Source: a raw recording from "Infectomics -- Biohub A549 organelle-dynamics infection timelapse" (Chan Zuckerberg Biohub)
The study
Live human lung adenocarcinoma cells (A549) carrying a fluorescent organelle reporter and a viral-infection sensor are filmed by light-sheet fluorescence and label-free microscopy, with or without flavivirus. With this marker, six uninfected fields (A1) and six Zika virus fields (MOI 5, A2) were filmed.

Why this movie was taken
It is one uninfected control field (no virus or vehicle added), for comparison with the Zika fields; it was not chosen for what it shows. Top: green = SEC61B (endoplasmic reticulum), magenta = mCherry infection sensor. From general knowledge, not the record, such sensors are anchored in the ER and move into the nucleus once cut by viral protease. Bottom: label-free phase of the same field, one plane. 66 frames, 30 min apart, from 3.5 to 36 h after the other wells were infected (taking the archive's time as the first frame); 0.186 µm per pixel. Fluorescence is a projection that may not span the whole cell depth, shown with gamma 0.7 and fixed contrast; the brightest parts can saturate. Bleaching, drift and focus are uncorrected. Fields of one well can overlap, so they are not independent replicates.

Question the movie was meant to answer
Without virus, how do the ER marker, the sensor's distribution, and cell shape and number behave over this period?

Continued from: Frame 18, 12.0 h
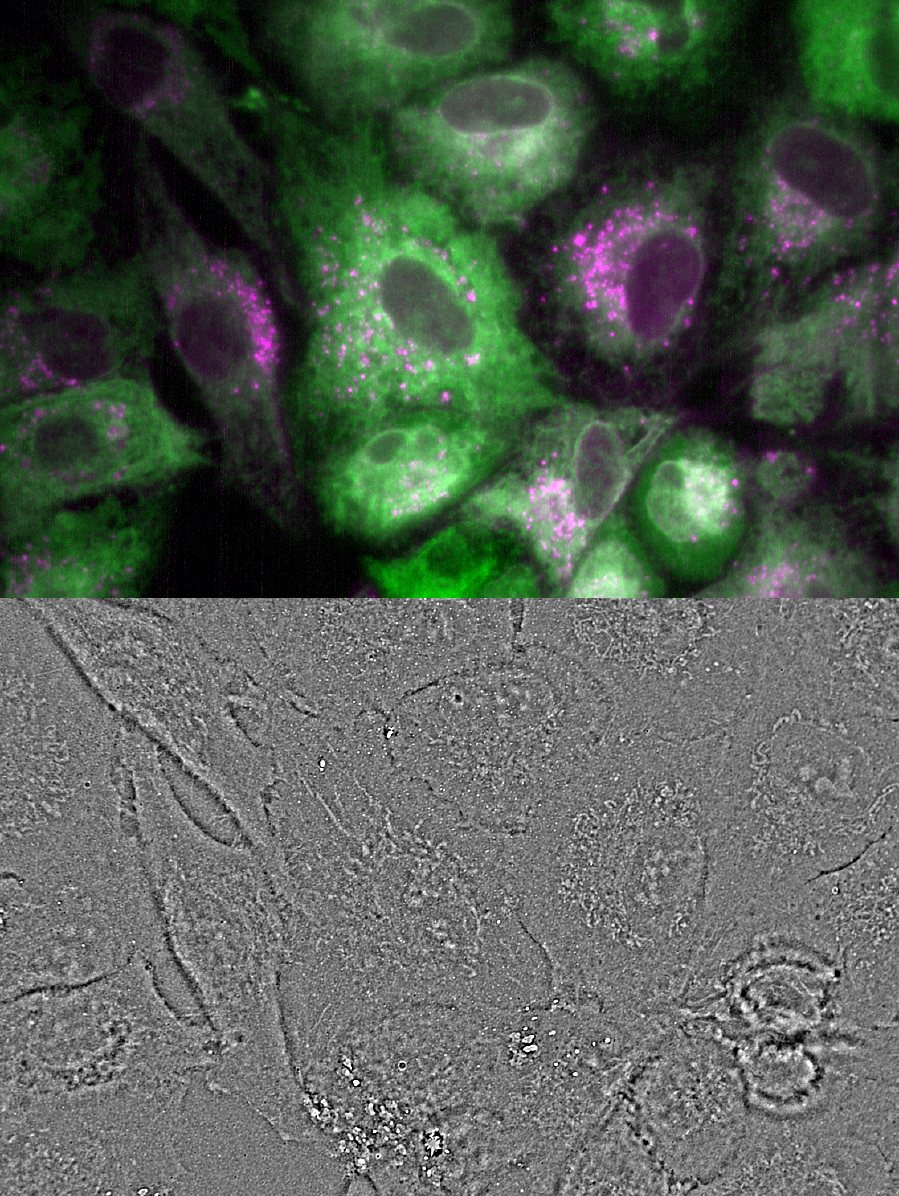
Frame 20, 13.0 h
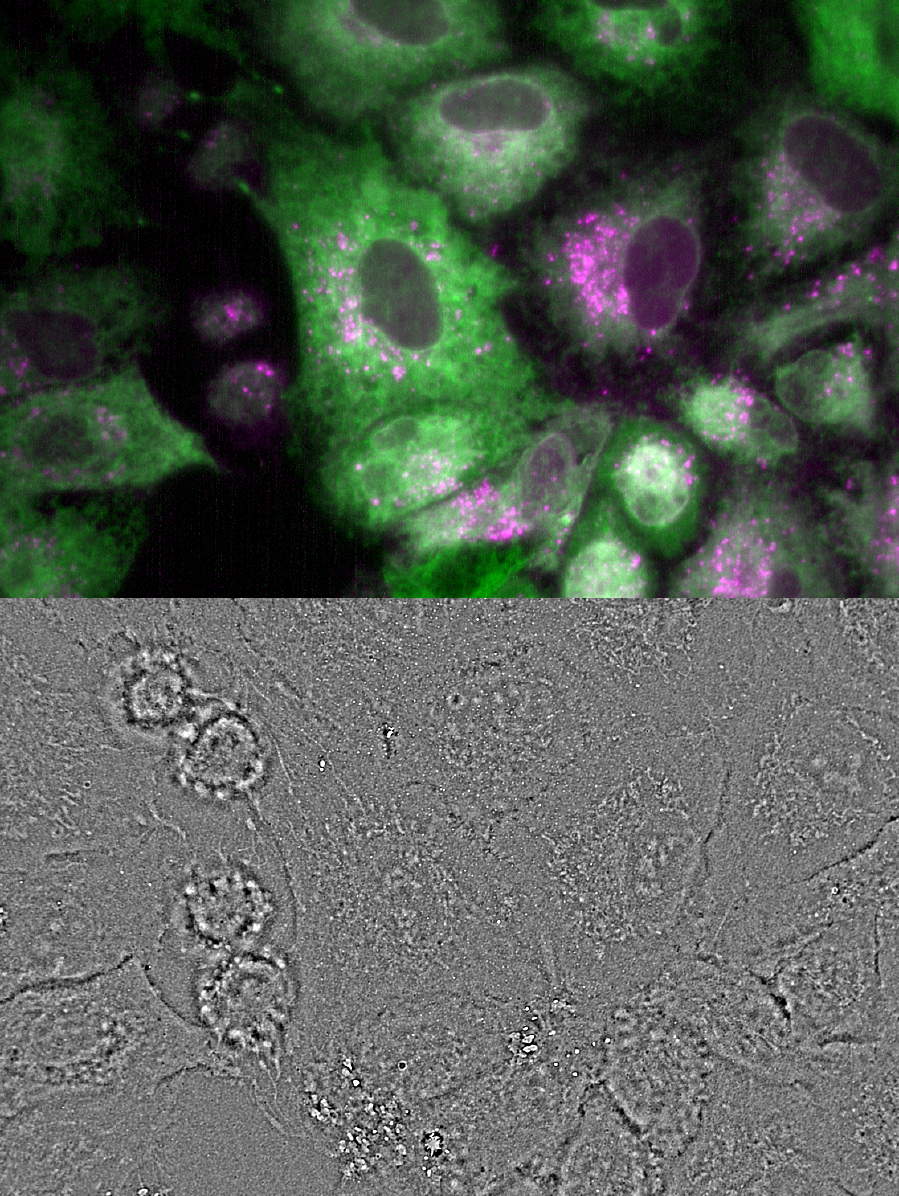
Three divisions now account for most of the change. The right-hand cell's two rounded bodies flatten by 12.5 h into living daughters, both with ER, a nuclear outline and sensor puncta, and by 13.0 h they lie side by side. This settles mitosis over death and supports the idea that their ER signal had been low because they rose out of the projected depth.

The two slender cells then round almost together. Each is flat with an intact nucleus at 12.0 h, a contracted, thick-edged spindle at 12.5 h, with fine retraction fibres at the lower ends, and a pair of round bodies at 13.0 h. Each pair lies along the mother's long axis, as expected when cell shape and residual adhesions orient the spindle. The close timing may mean they are sisters. Beaded edges suggest cortical blebbing, and SEC61B is again faint, so respreading must confirm survival. Their retraction exposes a broad gap beside the large central cell.

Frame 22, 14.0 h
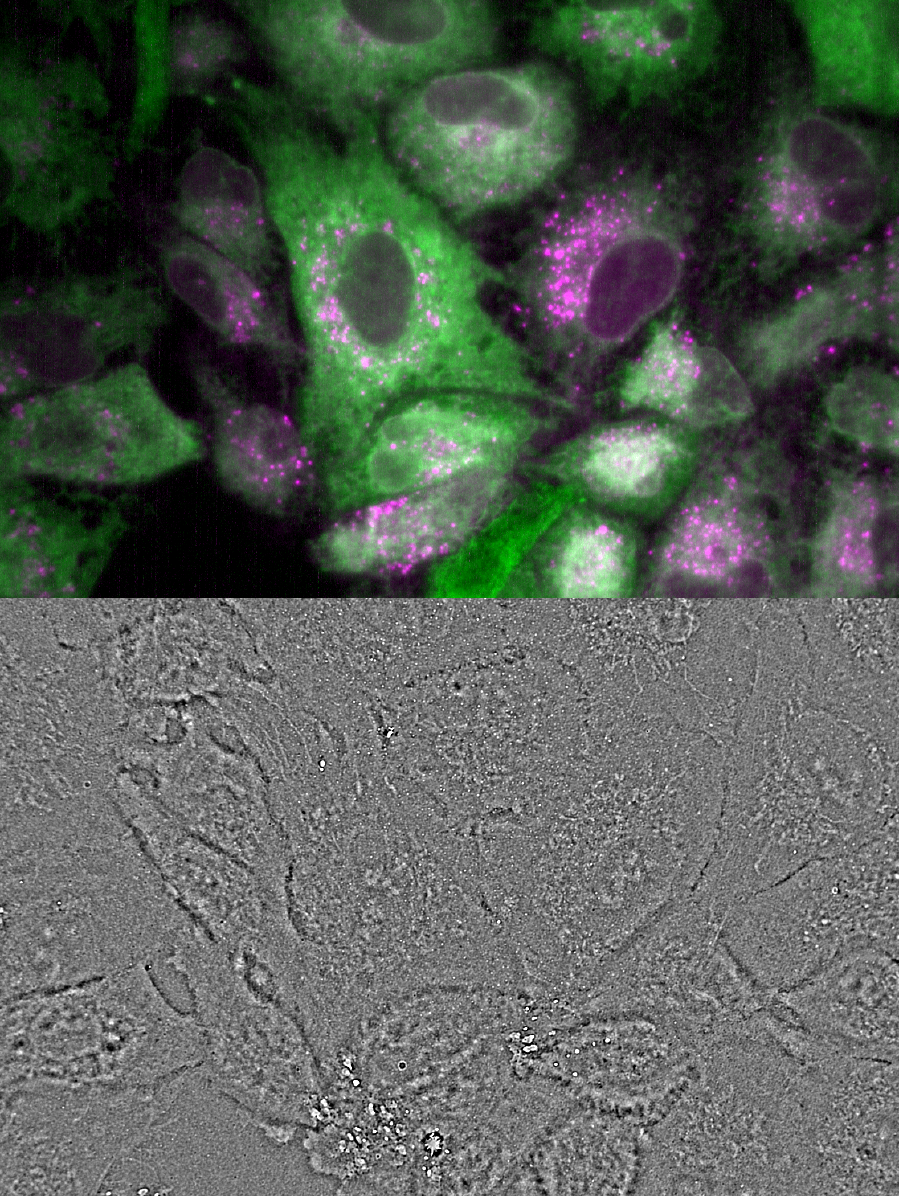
All four daughters of the slender cells survive, settling the doubt raised by their blebbed edges at 13.0 h. By 13.5 h three have flattened, while the topmost stays round until it spreads by 14.0 h, probably because adhesions re-form at different rates after mitosis. The lower sisters separate with fine strands between them, likely retraction fibres. One upper and one lower daughter elongate and end up side by side, refilling part of the gap. Nuclear outlines, ER and sensor puncta reappear in three daughters; the topmost remains faint, perhaps still too thick or out of plane.

Below the large central cell, the puncta-bearing cell withdraws its right end and a SEC61B-rich neighbour pushes a broad process into the space. A dense-ER cell to the right elongates.

The puncta-rich cell's nucleus tilts by 14.0 h as its puncta fan out, without clear nuclear sensor gain. Even the newly divided cells keep sensor puncta outside their nuclei, so mitotic envelope breakdown does not by itself mimic the infection signal here.

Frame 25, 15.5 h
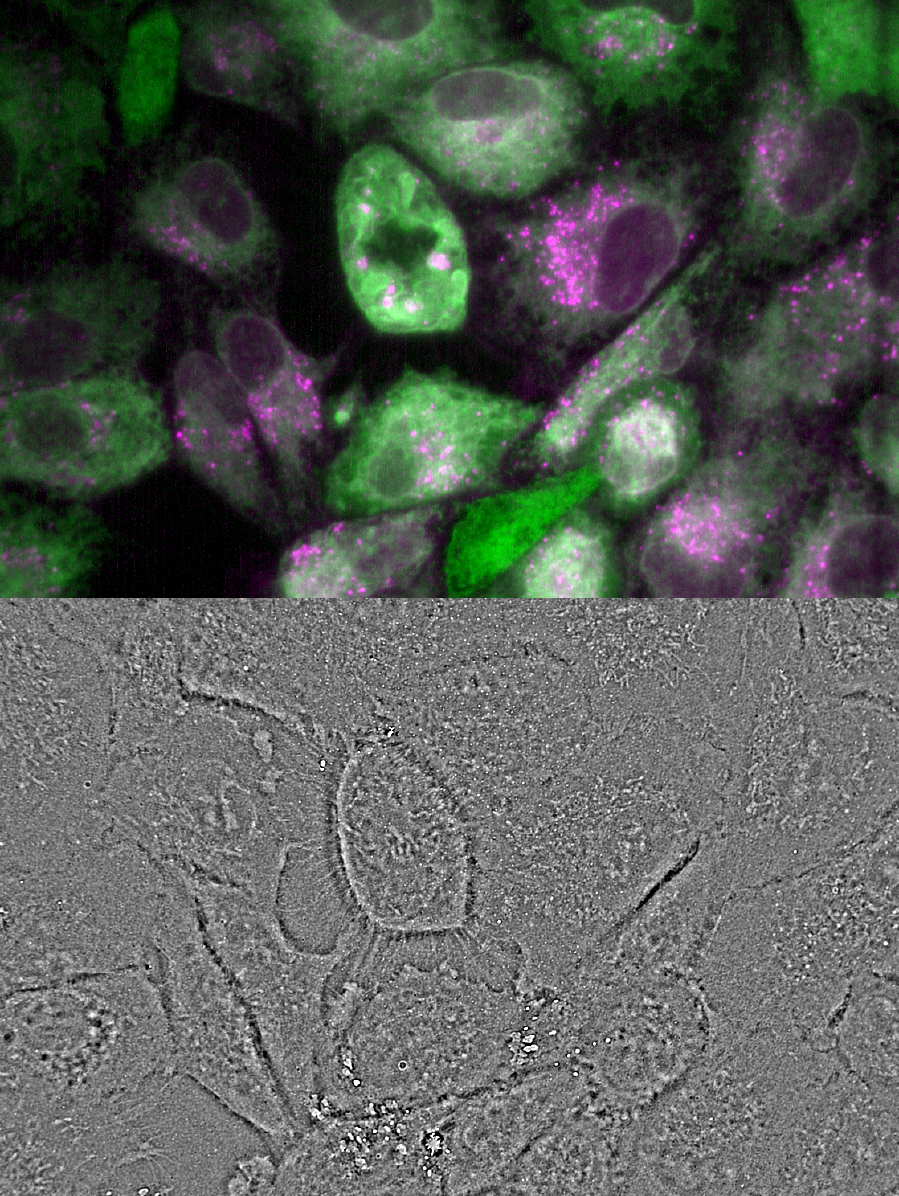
The large central cell is very probably entering mitosis, the fifth cell here to do so. Its nucleus becomes rounder by 14.5 h. Its sensor puncta have been gathering inward for hours: their median distance from the nucleus was about 9 µm at 8.0 h and 6 µm at 14.0 h, and by 15.0 h, at about 4.5 µm, they form a ring around the still intact nucleus. This slow approach suggests inward transport on microtubules before adhesion is lost, though narrowing of the cell may contribute. Within the next half hour the broad cell contracts to a smooth oval. Retraction fibres radiate from its edge to former adhesion sites, and a small ER-containing remnant stays behind. Its ER is now packed in thick layers around an irregular dim centre without an envelope rim, as expected because the spindle occupies a membrane-free zone with ER packed outside it (PMC9066052). The unblebbed outline argues against death, but division must confirm it. The puncta have merged or clustered into a few larger bodies, all outside the centre.

Its retraction opens wide gaps. Beside it, the upper slender-cell daughter spreads while another slides down next to its neighbour, and the small pale cell below the puncta-rich cell stretches into a spindle. No interphase nucleus clearly gains sensor.

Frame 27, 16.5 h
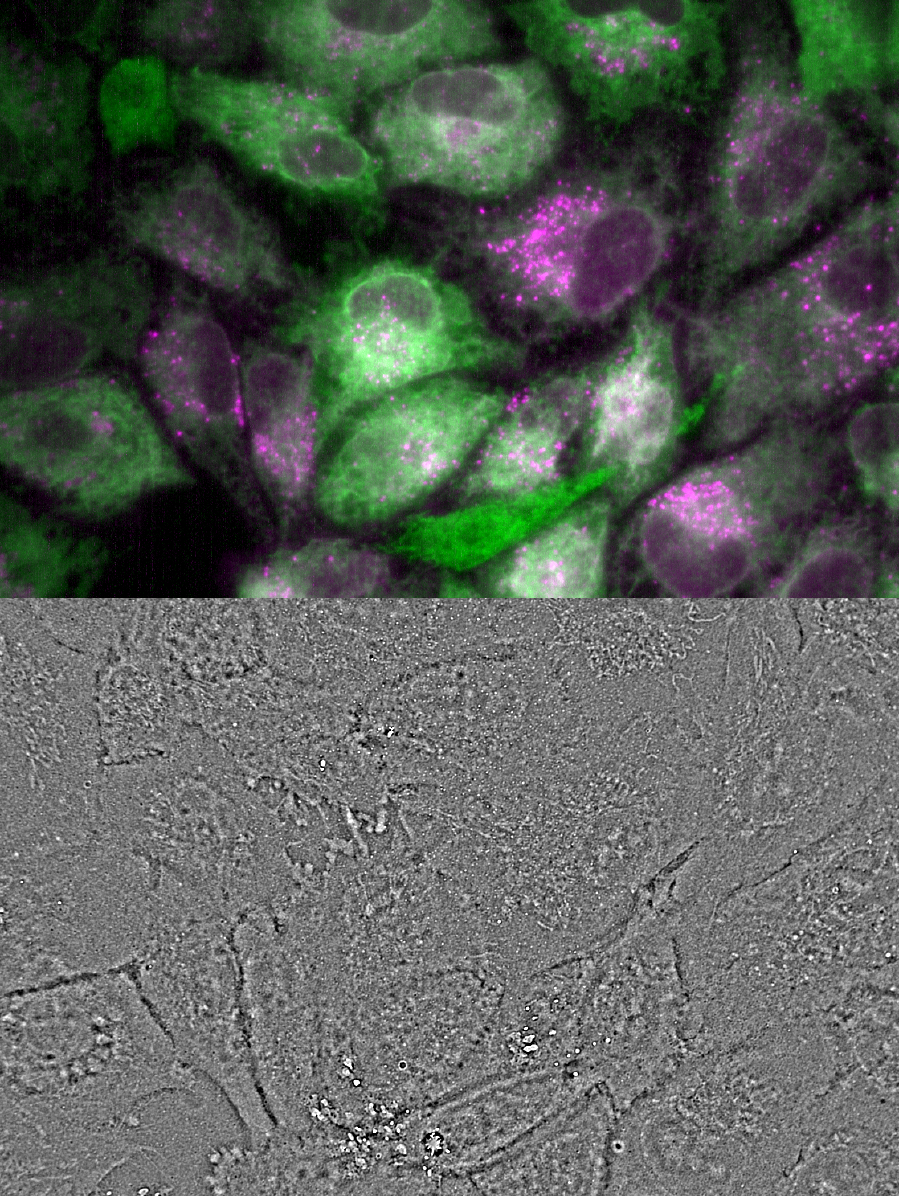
The large central cell completes mitosis, confirming the division suspected at 15.5 h. By 16.0 h two daughters have separated along the mother's long axis and already flattened, with ragged, active edges facing each other. The upper daughter sends a long ER-filled process into the vacated space, while the lower extends several, one reaching the ER remnant left behind, which it may have reabsorbed. This suits respreading along retraction fibres to former adhesion sites. Both show envelope rims and ER network by 16.5 h, so the thick mitotic layers were temporary.

The few large sensor bodies give way to many small puncta, suggesting they were mostly clusters rather than permanent fusions. The lower daughter receives visibly more, so division alone can make sensor content uneven. Neither nucleus fills with sensor.

Nearby, the round dense-ER cell becomes angular and extends upward by 16.5 h, the slender cell beside it shortens, and the SEC61B-rich cell below draws into a spindle. Growth and respreading are closing the gaps.

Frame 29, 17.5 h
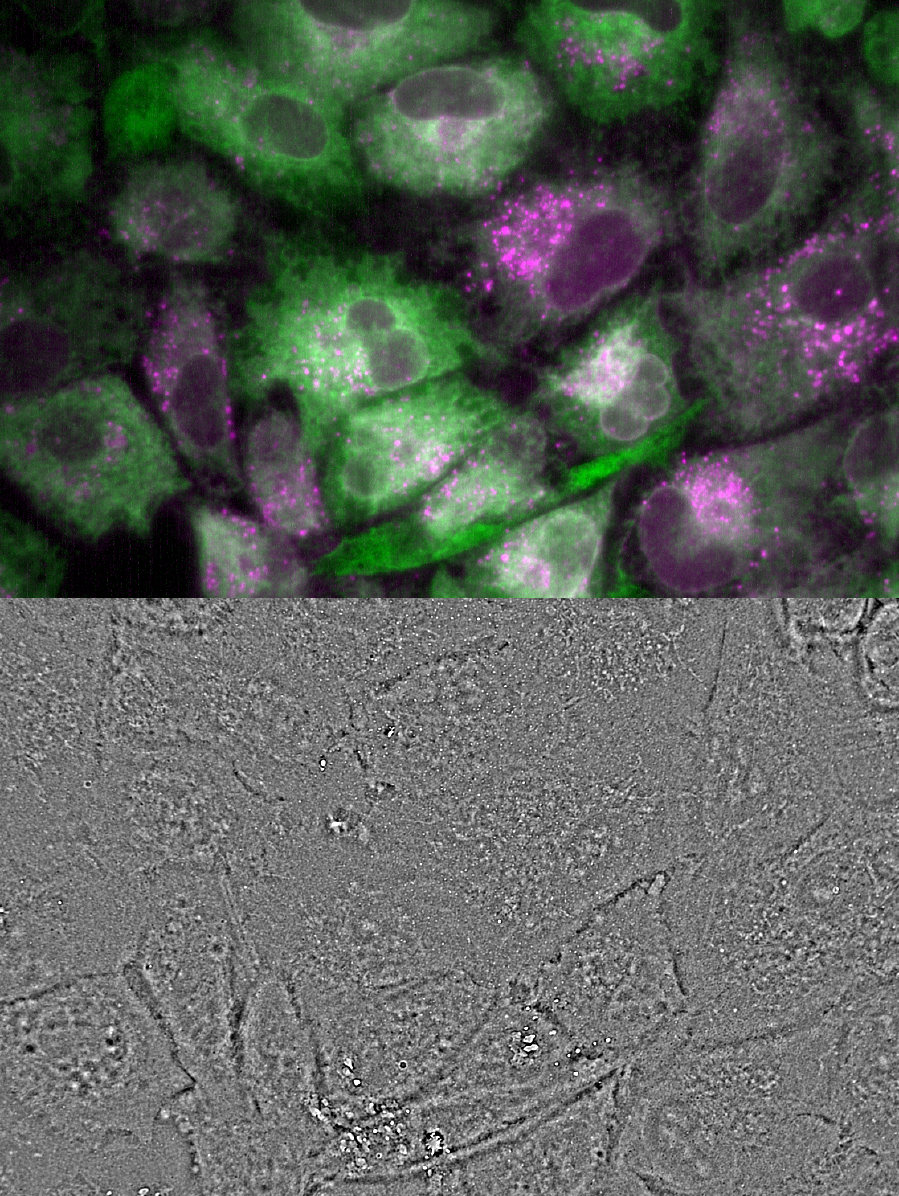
A sixth cell very probably divides, at the upper-right edge. This SEC61B-rich cell is flat at 16.5 h, thick-edged by 17.0 h and replaced by two round bodies by 17.5 h. Respreading must confirm that both survive.

The large central cell's daughters keep flattening. Their ragged facing edges settle as ER-filled margins refill the space between them, probably by actin-driven spreading with ER following microtubules. The upper daughter's nucleus broadens. The lower daughter's goes from oval to indented by 17.0 h and clearly two-lobed by 17.5 h, with ER and sensor puncta spreading beside the cleft. Inward microtubule pressure could deepen the cleft, though rotation may expose it. The dense-ER cell likewise reveals a strongly lobed nucleus as its overlying ER shifts aside, so lobing needs no virus.

The SEC61B-rich spindle cell stretches thin between its neighbours, its left end advancing about 12 µm. Puncta remain cytoplasmic, with no clear nuclear gain.

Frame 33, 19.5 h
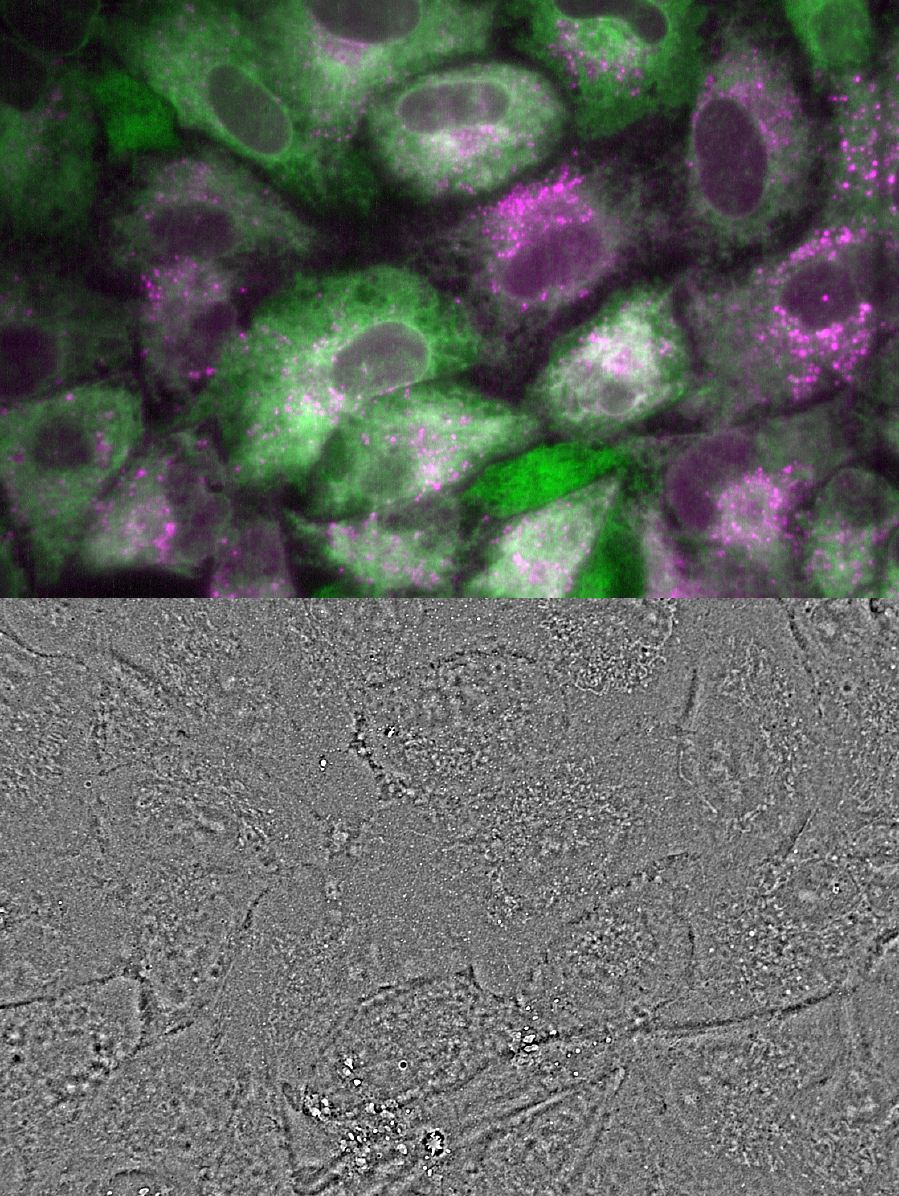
The lower daughter of the large central cell rounds out its two-lobed nucleus while staying in interphase. One lobe has shrunk by 18.0 h, and by 18.5 h the nucleus is a single oval with a continuous envelope rim. Easing microtubule or neighbour pressure could allow this, though rotation may hide the cleft; either way, such lobing is not lasting damage.

The SEC61B-rich spindle resolves by 18.0 h into two separate ER-filled bodies. The left one shrinks against the bottom edge until only a trace remains at 19.5 h, while the right one about doubles its visible area. Another SEC61B-rich body rises from the bottom edge beside it. I saw no rounding, so one long cell gathering its contents into its right end, or two overlapping cells parting as one leaves the field, explains this better than division; the single stretched cell I described at 17.5 h remains uncertain.

At the upper-right edge, the round pair flattens by 18.0 h, supporting division, but I cannot trace both daughters. A puncta-bearing cell crawls into the lower-left gap and largely closes it as its neighbour retracts. Sensor puncta stay outside nuclei, with no clear nuclear gain.

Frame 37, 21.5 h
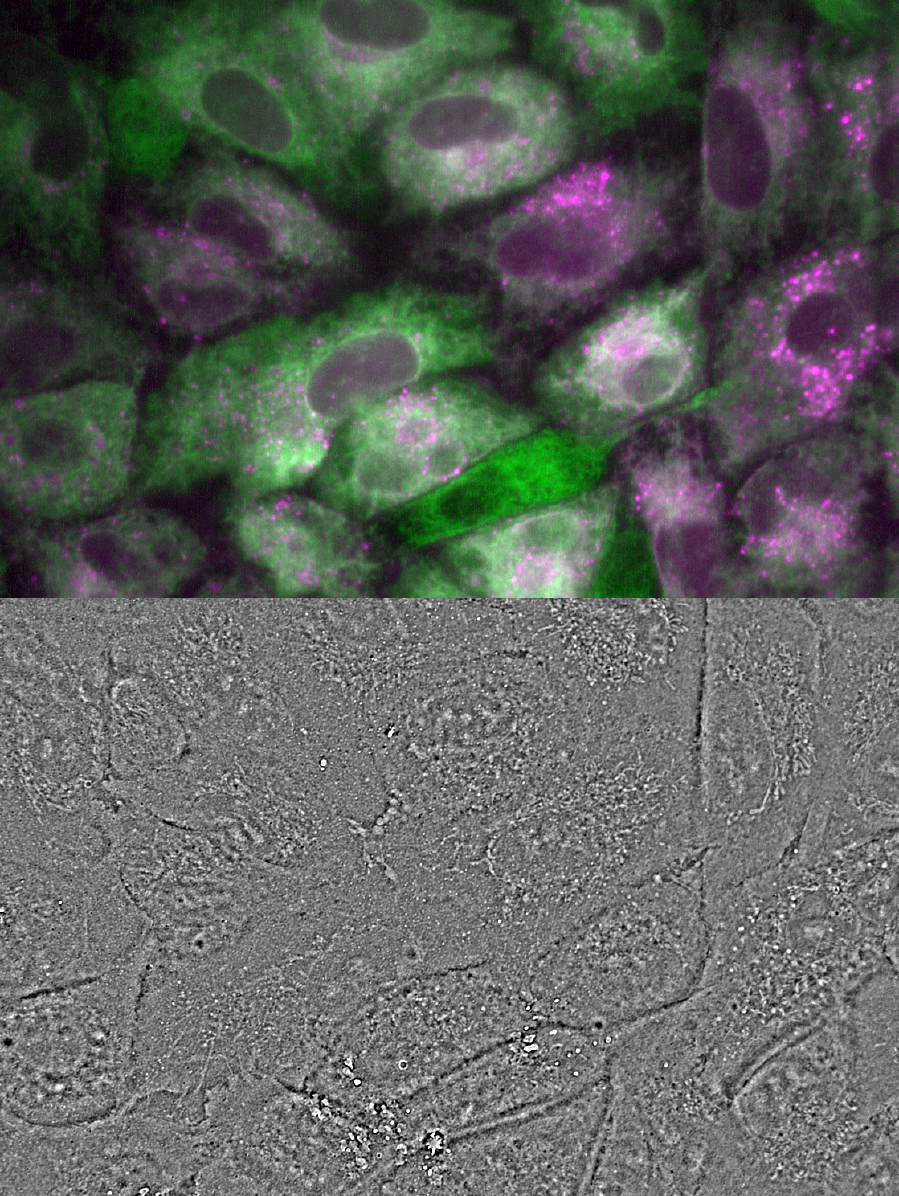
Migration again dominates, with no convincing new division or death. The SEC61B-rich body left by the spindle steadily pushes its lower-left end about 15 µm between its neighbours. By 21.0 h it shows its own nucleus, and by 21.5 h a thin ER-filled process reaches the other way. The spindle's left-hand body is no longer in view. The SEC61B-rich body now beside it is the one that climbed from the bottom edge, and it sinks back toward that edge after 20.5 h. It was not seen to arise from the spindle, so nothing here shows that the two are sisters.

Displacement runs from cell to cell: the paler cell ahead of the advancing end shifts left, while a puncta-bearing cell climbs from the bottom edge, a sliver at 20.0 h and nucleated by 21.5 h, as its neighbour moves right. The lower daughter of the large central cell spreads left where a smaller cell withdraws, probably by actin-driven protrusion. Its nucleus lengthens but stays single-lobed.

The dense-ER cell's nucleus looks divided at 20.5 h but has one clear rim at 21.5 h, so rotation or overlying ER changes its apparent lobing. The puncta-rich cell's puncta reshuffle above a nucleus whose sensor haze persists without clear gain.

